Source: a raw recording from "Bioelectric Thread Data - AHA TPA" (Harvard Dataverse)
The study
The authors make fibrin threads seeded with human iPSC-derived cardiomyocytes (WTC-GCaMP6f) and 5% cardiac fibroblasts, meant to carry excitation between pieces of heart tissue, and map them under different fabrication and culture conditions.

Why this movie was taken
It is one of repeated trials on one thread, unpaced or paced at 0.5-2 Hz, so trials are not independent; it was not chosen for what it shows. Culture was RPMI/B27 (inferred from file names). Four panels show one field. Top: voltage-dye camera (di-4-ANEPPS), raw at left, -dF/F (0-2%) at right; motion and vibration dominate, so it is not a reliable voltage readout. Bottom: GCaMP6f, raw at left, dF/F (0-18.6%) at right, brighter = higher calcium. Channel identities are inferred. Change runs black-purple-orange-pale yellow against a running baseline (2 s top, 4 s bottom), lightly smoothed and damped in dim areas. 409 frames of 20 ms, averaged from 1 ms frames, 0-8.18 s; 60 µm per displayed pixel, 12 mm field. Nine stimuli (1.1 Hz), first at 0.29 s, then every 0.909 s; site logged "top right". No clock or stimulus mark is noted. Motion is uncorrected; edge flicker may be movement, glow beside tissue scattered light. Use of a contraction blocker is not recorded.

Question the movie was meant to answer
Does calcium in the thread change during 1.1 Hz pacing, when relative to the stimuli, and where?

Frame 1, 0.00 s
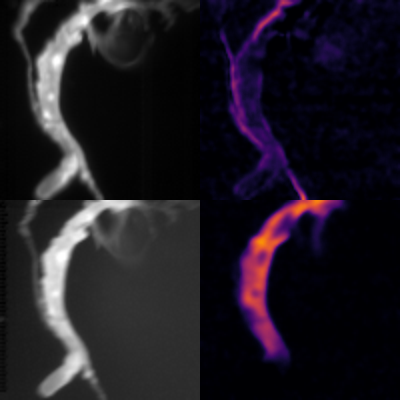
The thread is a fibrin cord populated by iPSC-derived cardiomyocytes with a few fibroblasts. In coupled cardiac tissue, an action potential passes from cell to cell through gap junctions, opens L-type calcium channels and triggers calcium release from the sarcoplasmic reticulum. Calcium binding makes GCaMP6f brighter, then the signal fades as SERCA and sodium-calcium exchange clear the ion. The experiment asks whether each 1.1 Hz stimulus evokes such a transient, and how far along the cord it reaches.

The cardiomyocytes already hold calcium above their running baseline, 0.29 s before the first listed stimulus. GCaMP6f dF/F is raised along the curved main cord, strongest in its upper part and weaker toward the lower fork. This is probably a transient in progress, from a spontaneous beat or earlier pacing; one frame cannot show whether it is rising or decaying. The short branch below the fork fluoresces in the raw image yet shows no calcium rise, so an excitation wave may not have reached it yet, or its cells may be quiescent, uncoupled or few. Two dim spots in the cord match bright raw spots, where high static fluorescence probably dilutes the fractional change. The outlined edges in the voltage-dye panel fit movement better than depolarisation.

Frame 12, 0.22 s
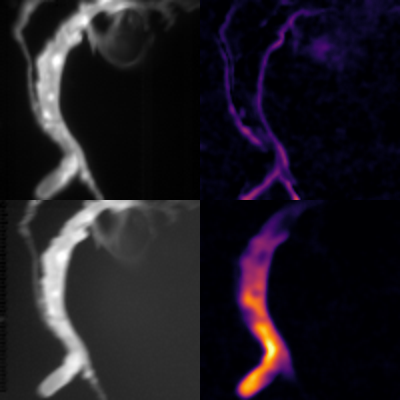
The cardiomyocytes are passing an excitation wave down the cord: calcium falls first at the upper end, while it is still rising at the fork and then in the short branch. This order shows the earlier signal was a travelling transient, recovering upstream as cells downstream were recruited. The branch cells are therefore alive and coupled to the cord. Calcium rises along its roughly 3 mm length over about 0.1 s, suggesting a few centimetres per second, a rough figure that would fit slow gap-junctional conduction.

Upstream, SERCA and sodium-calcium exchange are probably clearing calcium, and GCaMP6f's own decay slows the apparent fall. The wave comes from the direction of the logged pacing site but precedes the first listed stimulus, so it was either spontaneous or evoked before recording. The thin strand beyond the fork shows little signal. Voltage-panel edges switch from the cord's outer to its inner side, which reports only sideways movement; vibration could cause it as easily as contraction.

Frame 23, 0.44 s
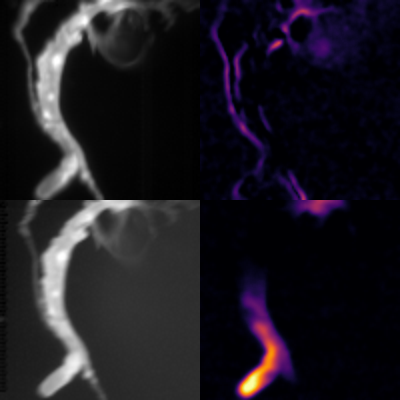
Cardiomyocytes at the upper end of the thread start a new calcium transient while those at the lower end are still finishing the last one. The new GCaMP6f rise first shows at about 0.36 s, some 70 ms after the listed 0.29 s stimulus, and then strengthens and spreads along the upper tissue. Its place and timing fit capture of that stimulus, the delay covering conduction from the electrode and the build-up of calcium and indicator signal. One beat cannot exclude a spontaneous rhythm that happens to coincide. The rise fills tissue rather than an edge, so movement alone is unlikely to explain it.

Meanwhile, calcium recovery moves down the cord: the upper part returns close to its baseline, the fork begins to fade, and the short branch reaches its strongest signal. The upper cells are therefore probably excitable again, though the new wave has not yet entered the main curve.

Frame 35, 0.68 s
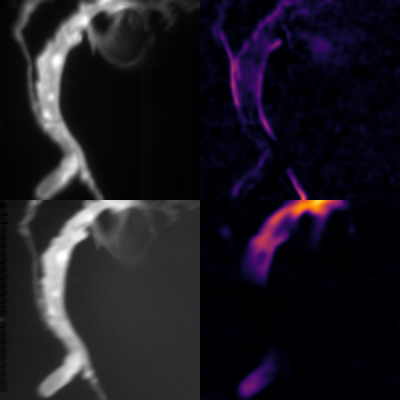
The cardiomyocytes carry the new excitation into the main curve of the cord, each region recruiting the next. The calcium front advances steadily about 5 mm in 0.24 s, roughly 2 cm/s, close to my earlier estimate from the short branch. That steadiness and the shared direction fit gap-junctional conduction from the upper end. The front enters tissue that had largely recovered from the previous beat, and a quiet stretch separates it from the fading transient in the branch.

Behind the front, calcium at the upper end is still climbing about 0.3 s after it began. Such a slow rise probably reflects immature release coupling, plus averaging over many cells. Recovery sweeps through the fork while the branch dims.

The voltage panel now shows a faint fill across the upper-middle cord, reaching slightly beyond the calcium front. Depolarisation leading calcium would look like this, but contraction could too.

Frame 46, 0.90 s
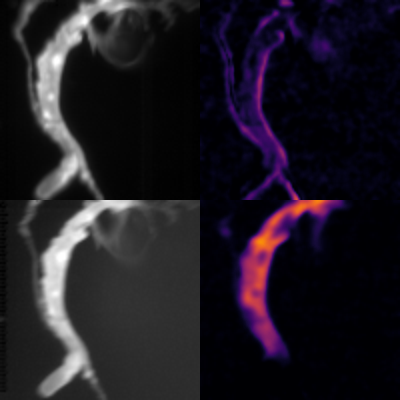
The cardiomyocytes now carry the paced-looking wave through the rest of the main curve to the fork, without slowing or failing. The calcium front covers about 4.5 to 5 mm in 0.22 s, again near 2 cm/s, so conduction is fairly uniform along the cord. The front briefly leads along the inner side of the bend, perhaps because that path is shorter. Behind it, calcium keeps building in the main curve, while the upper end passes its peak and starts to decline roughly 0.4 s after its rise began.

The branch cells fall to their lowest calcium by about 0.8 s, before the new wave reaches them. This need not be full rest: the display subtracts a running baseline, and raw GCaMP6f keeps falling until shortly before the next rise.

The cord now resembles its state at 0.00 s, about one pacing period ago, so the earlier beat was probably paced before recording, though a spontaneous rhythm of similar rate is not excluded.

The faint voltage-panel fill has moved down with the front and faded upstream. Travelling depolarisation and repolarisation would do this, but so could a contraction wave.

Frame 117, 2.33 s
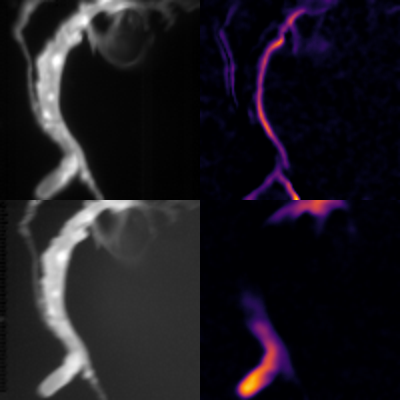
The cardiomyocytes are following the pacing one-to-one: the first two listed stimuli have each been followed by a calcium wave running the whole length of the cord and its short branch, and a third wave has just begun. The GCaMP6f pattern at 2.33 s nearly repeats that at 1.42 s, one pacing interval earlier, and new upper-end transients appear soon after the stimuli, faintly by 2.2 s after the one at 2.11 s. This locking strengthens the case for capture, although a matching spontaneous rhythm remains possible. The front again covers about 2 cm/s, with no dropped beat or obvious alternation in strength.

Branch cells peak around 2.1 to 2.2 s, about a second after their stimulus, so their calcium is still high when the next beat begins upstream. Slow conduction and long transients therefore let two waves share the cord, apparently without collision, because upstream cells have largely recovered. The fork and branch show the largest fractional rise, but their absolute GCaMP6f swing is no larger than at the upper end, so lower resting fluorescence probably explains much of it. Voltage-panel edges keep switching sides faster than the beat, which points to vibration more than contraction.

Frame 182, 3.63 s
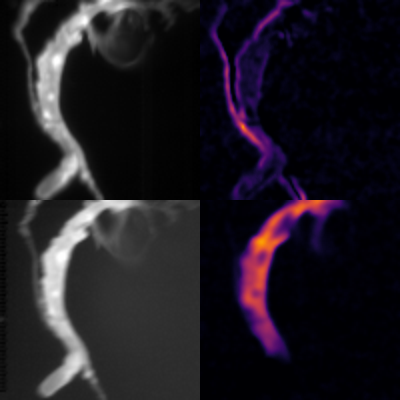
The cardiomyocytes have completed another full calcium cycle, still capturing one-to-one with steady conduction. At 3.63 s, about 0.61 s after the fourth listed stimulus, the front sits just above the fork, where it was at 2.73 s, about 0.62 s after the third. Upstream dF/F also matches closely, so arrival time and release vary little between these beats. Front speed stays near 2.1 cm/s.

Branch calcium rises from about 2.8 s and is nearly down to the running baseline by 3.5 s, leaving only a short gap before the next wave. The visible transient of roughly 0.7 s fills most of the 0.909 s interval, partly because GCaMP6f reports slowly. Raw fluorescence is still drifting down until just before the next rise, so these cells probably do not fully return to resting calcium even at 1.1 Hz, and would recover less at 2 Hz.

The bright side of the voltage-panel edges differs at this matched beat phase, so vibration or other movement not locked to pacing is likely their main source.

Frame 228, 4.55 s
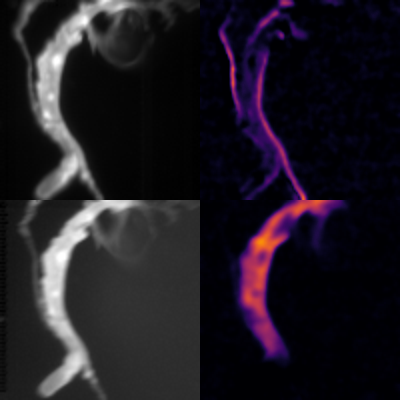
The cardiomyocytes capture again, so the fifth listed stimulus (3.93 s) has launched another wave, now nearing the fork. At 4.55 s, 0.62 s after it, calcium has the same distribution as at the matched phase one beat earlier. The upper end is quiet at 3.93 s and rising by 4.09 s, and the front then advances at about 2.2 cm/s. Four complete beats and a matching fifth, without visible drift, suggest conduction and calcium release have reached a steady state at this rate.

Recovery sweeps down the cord behind the previous wave at roughly the front's speed, leaving a quiet gap around 4.1 to 4.25 s. Transient duration therefore seems similar along the cord, so distal cells are probably not clearing calcium much more slowly. The hanging strand near the upper end brightens weakly and progressively later toward its tip, by about 0.2 s over 2 to 3 mm; this fits conduction through sparse cardiomyocytes better than scattered light, which should rise with its source.

Voltage-panel edges again differ at matched phase, supporting unlocked movement. A fainter fill travels with the wave, but could be depolarisation or contraction.

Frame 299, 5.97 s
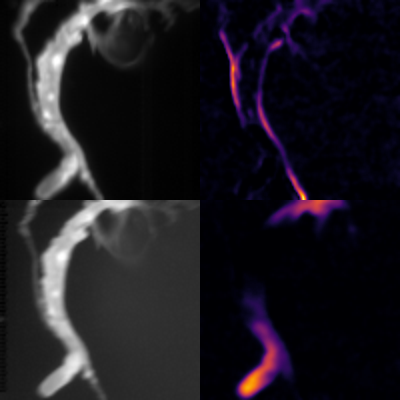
The cardiomyocytes complete the sixth paced wave and begin the seventh, still one-to-one. At 5.97 s, about 0.23 s after the seventh listed stimulus (5.74 s), GCaMP6f matches the 5.07 s pattern, at nearly the same delay after the sixth: calcium is rising at the upper end, the main curve is recovered, and the branch is fading from its peak. The upper end is quiet at 5.75 s and faintly rising by 5.85 s, the same roughly 0.1 s latency seen four beats earlier. A spontaneous rhythm would have to match the pacing rate within about 1% to mimic this, so capture is now the much likelier explanation.

The front still covers about 2 cm/s, and branch calcium peaks around 5.8 s, near one second after its stimulus. Excitability and calcium release therefore seem stable, although the running baseline would hide a slow drift in resting calcium. Voltage-panel edges again differ at matched phase, so they add little.

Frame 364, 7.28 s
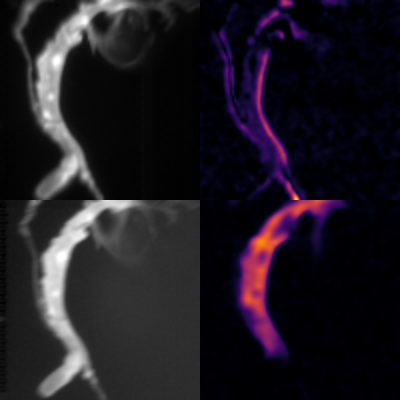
The cardiomyocytes finish the seventh paced wave and carry the eighth almost to the fork, still one-to-one. At 7.28 s, about 0.63 s after the eighth listed stimulus (6.65 s), GCaMP6f nearly matches 6.38 s, at the same phase of the beat before: the upper cord is active, while the branch is near its lowest calcium and awaits excitation. The upper end is quiet at 6.70 s and rising by 6.76 s, so its latency is within the earlier range, and the front still travels at about 2.1 cm/s.

At that speed, successive waves should lie about 19 mm apart, and a visible transient of about 0.7 s spans roughly 15 mm. This fits the nearly 4 mm of quiet tissue between front and preceding tail near 7.0 s. The gap marks where calcium is lowest, not necessarily fully at rest; refractoriness depends on the action potential, which the calcium signal does not give.

The faint voltage-panel fill again moves down with the calcium front, despite changing edges. This supports a beat-locked component, but one beat cannot separate depolarisation from contraction.

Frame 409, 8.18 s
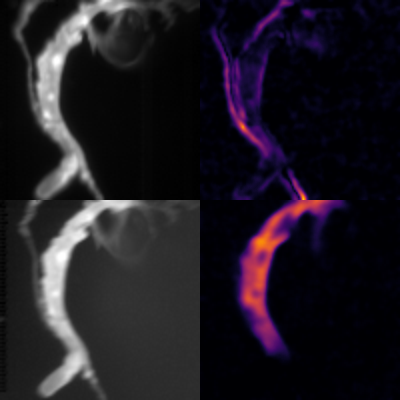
The cardiomyocytes finish the eighth paced wave and carry the ninth, last listed one to just above the fork as recording ends. Fork and branch GCaMP6f peaks near 7.6 s, about 0.95 s after the eighth stimulus, and the branch is back at its running baseline by 8.18 s. The ninth stimulus (7.56 s) therefore falls when upstream calcium is lowest and the branch is near its peak. The upper end is rising by 7.7 s, and the front advances at about 2.2 cm/s, keeping roughly 3 mm of quiet cord behind the preceding tail. At 8.18 s calcium nearly matches 7.28 s.

Over the movie, each of nine stimuli is followed by a calcium wave from the upper end, with eight reaching the branch. One-to-one capture with stable gap-junctional conduction is the simplest explanation. Two unpaced trials of this thread support it: each shows a single wave in 8 s, and that wave starts in the lower main curve rather than at the upper end. Averaged over the beats, the voltage-dye fill rises abruptly, about 0.1 s before calcium is half-risen, along most of the cord. That order favours depolarisation, since contraction should follow calcium, although movement keeps it from being a clean voltage record.

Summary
The thread's cardiomyocytes act as a coupled cable. In such tissue, excitation passes through gap junctions and each cell releases calcium, which GCaMP6f reports before SERCA and sodium-calcium exchange clear it. At 0.00 s a wave is already crossing the cord. It reaches the fork and short branch by about 0.2-0.4 s and falls to the running baseline there by 0.8 s. After the first listed stimulus (0.29 s), a new rise starts at the upper end at about 0.36 s, enters the main curve by 0.68 s and nears the fork at 0.90 s. The branch peaks roughly a second after each stimulus. Front speed is about 2.1 cm/s, so an old transient is still fading in the branch as the next begins upstream (2.33, 5.97 s). The cycle repeats every 0.91 s, without dropped beats or alternation. Raw fluorescence never settles to a flat rest between beats, so calcium is probably not fully cleared at this rate. The ninth wave is above the fork when recording ends at 8.18 s.

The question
Yes, calcium changes in step with 1.1 Hz pacing. Each of nine stimuli is followed within about 0.1 s by a rise at the upper end, nearest the logged electrode, with a delay that varies by only a few milliseconds. Calcium rises above the fork by about 0.6 s and peaks in the branch near 1 s; eight waves complete this route (0.68, 2.33, 5.97 s; kymograph). The thin outer strand shows no clear response of its own. The pre-stimulus wave was already in phase: 0.00 s closely matches 8.18 s, nine intervals later, as earlier pacing would explain. This trial alone cannot exclude a matching spontaneous rhythm, but other trials of the thread make one very unlikely. Unpaced, it fires once in 8 s, from the lower main curve; paced at 1.4 or 1.5 Hz, it follows those rates. The voltage panel is dominated by vibration near 2.8 Hz. Averaged over beats, it holds a small travelling signal that leads calcium, which fits depolarisation but is not a clean record of it.

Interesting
1. Conduction is slow, near 2.1 cm/s, and about 1.9 cm/s at 1.4-1.5 Hz. Stem-cell cardiomyocyte sheets reach about 9 cm/s at 1 Hz [PMC7844414], and ring tissues about 21 (ventricular) or 4 cm/s (atrial) at 1.5 Hz [PMC6946709]. Sparse gap junctions, low sodium current or loading by non-excitable cells, which slows cardiac strands [PMC7113375], could cause this. I am sure of the projected speed, not the cause. Connexin-43 staining, sodium-channel block and varied fibroblast fractions would test it.

2. Fork and branch cells show a larger fractional rise than much of the main curve, but their absolute swing is no larger than at the upper end, so lower static fluorescence probably explains much of it. Paced waves cross the stretch above the fork without delay, whereas in the unpaced trials a spontaneous wave was held up there, by about 0.3 s in one of them. Conduction safety may be low in that stretch. Ratiometric imaging, cell counts and premature stimuli would test both points.

3. Calcium climbs for about 0.35 s and stays visibly raised for about 0.7 s, along most of the cord. GCaMP6f's half-rise of about 10-20 ms [PMC5138832] is too quick to explain the climb, though its slower decay can lengthen the fall. Poorly synchronised release without T-tubules, described in iPSC cardiomyocytes [PMC10060306], is plausible, and regional averaging may add to it. Single-cell imaging, T-tubule staining and 2 Hz trials would test it.

